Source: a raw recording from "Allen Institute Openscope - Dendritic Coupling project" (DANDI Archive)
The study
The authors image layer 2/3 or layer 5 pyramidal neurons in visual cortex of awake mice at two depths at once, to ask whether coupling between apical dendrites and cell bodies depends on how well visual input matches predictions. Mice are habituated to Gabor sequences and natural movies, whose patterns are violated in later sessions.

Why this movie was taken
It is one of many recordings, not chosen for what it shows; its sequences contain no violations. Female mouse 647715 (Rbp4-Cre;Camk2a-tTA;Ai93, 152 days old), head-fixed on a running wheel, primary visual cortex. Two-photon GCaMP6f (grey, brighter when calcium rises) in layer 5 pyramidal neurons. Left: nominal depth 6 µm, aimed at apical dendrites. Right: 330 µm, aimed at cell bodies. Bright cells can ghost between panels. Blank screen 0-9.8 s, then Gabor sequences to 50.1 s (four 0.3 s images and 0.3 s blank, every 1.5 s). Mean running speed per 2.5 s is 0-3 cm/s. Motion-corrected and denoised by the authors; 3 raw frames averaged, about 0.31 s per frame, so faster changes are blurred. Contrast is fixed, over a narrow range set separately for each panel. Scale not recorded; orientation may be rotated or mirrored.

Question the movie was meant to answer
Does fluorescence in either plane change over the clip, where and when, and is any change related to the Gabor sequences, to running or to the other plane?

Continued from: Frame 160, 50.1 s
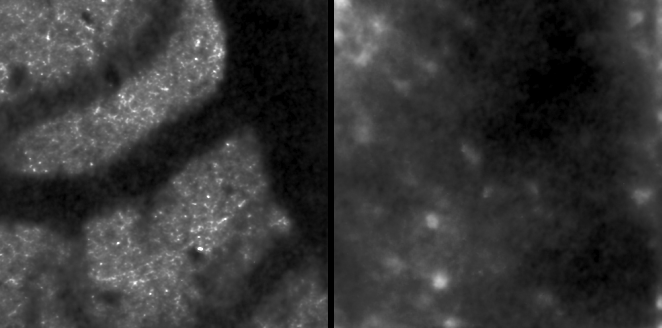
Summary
Layer 5 pyramidal neurons combine input near the soma with input to a tuft beneath the pia; GCaMP6f reports calcium entering each compartment during spikes, dendritic events or synaptic input. Here both compartments were sparsely active, with no population burst or tuft-wide event. One lower-edge neuron burst on the blank screen at 8.5 s, then repeatedly during the Gabors (about 11-12, 14.5, 17.6, 19.5, 23.3-24.0 and 29.6 s), before fading to near baseline by 35.6 s. Others took turns: an upper-edge cell (10.4, 28.4 s), a side-edge cell (11.0, 30.3, 40.3 s), a corner cell (16.4, 27.1, 31.8-33.4, 36.2-37.5, 46.6 s), a cell below the bright cluster (24.9 s), a large cell (33.4 s), a cell beside the side edge (37.8 s) and a bright lower cell (44.1 s). In the tufts, an oblique dendrite below the broad vessel flared nine times (from about 12.9, 20.2, 21.7, 23.3, 32.2, 35.3, 45.7, 47.3 and 48.9 s), and a short branch repeatedly flashed with the lower-edge cell. Slow brightness changes in deep neuropil were shared by indicator-free vessel lumens, so they are mostly background rather than activity.

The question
Fluorescence clearly changes in both planes, in individual cells and dendritic segments. Relation to the Gabors: the oblique dendrite's nine flares all began within about 0.4 s of a sequence start, far more tightly than expected by chance (Rayleigh p about 0.0003 for the nine rises), though it answered only 9 of 27 sequences. It gave no flare in the 9.8 s blank, which is too short to be conclusive. No deep cell showed comparable locking, and the lower-edge cell's first burst preceded the stimuli, so reliable visual drive of the cell bodies is unsupported. Relation to running: averaged over the same 2.5 s bins, neither plane's mean signal followed speed (correlations near -0.1), but speed spanned only 0-3 cm/s, so this is a weak test. Relation between planes: a short tuft branch rose with essentially every burst of the lower-edge cell, and with no other event of similar size; the match was better than at any shifted lag across the tuft field. The mid-plane profile and branches beyond the upper vessel also matched, but once (30.6-30.9 s). These fit soma–tuft coupling but, untraced, do not prove it.

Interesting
1. The oblique dendrite lit in the same segments, together with one across the broad vessel, at the start of some sequences and often several in a row (eighth to tenth, twenty-fifth to twenty-seventh). An onset-linked visual or predictive input, gated by brain state, could do this. I am fairly confident of the timing in this clip, not of the mechanism, and its soma may lie out of view. More sequences, shuffled image order and a pupil trace would test it.

2. The lower-edge neuron and one tuft branch rose together at 8.5, 11.3, 12.3, 14.2, 17.3, 19.5, 23.3-23.6 and 29.6 s, but branch size varied and was weak for the strong 23.3 s burst. Variable loss of back-propagating spikes would fit; in other V1 recordings about 40% of somatic events were lost before the tuft (PMC6974354). Common input is the alternative. Tracing this cell through the full depth would decide.

3. The lower-edge neuron burst for about 21 s, then showed no clear burst in the remaining 20 s. It may have switched state, adapted to the repeated Gabors or lost network drive. The change is clear, the cause unknown. Longer blank and Gabor blocks with pupil and running traces would separate these.

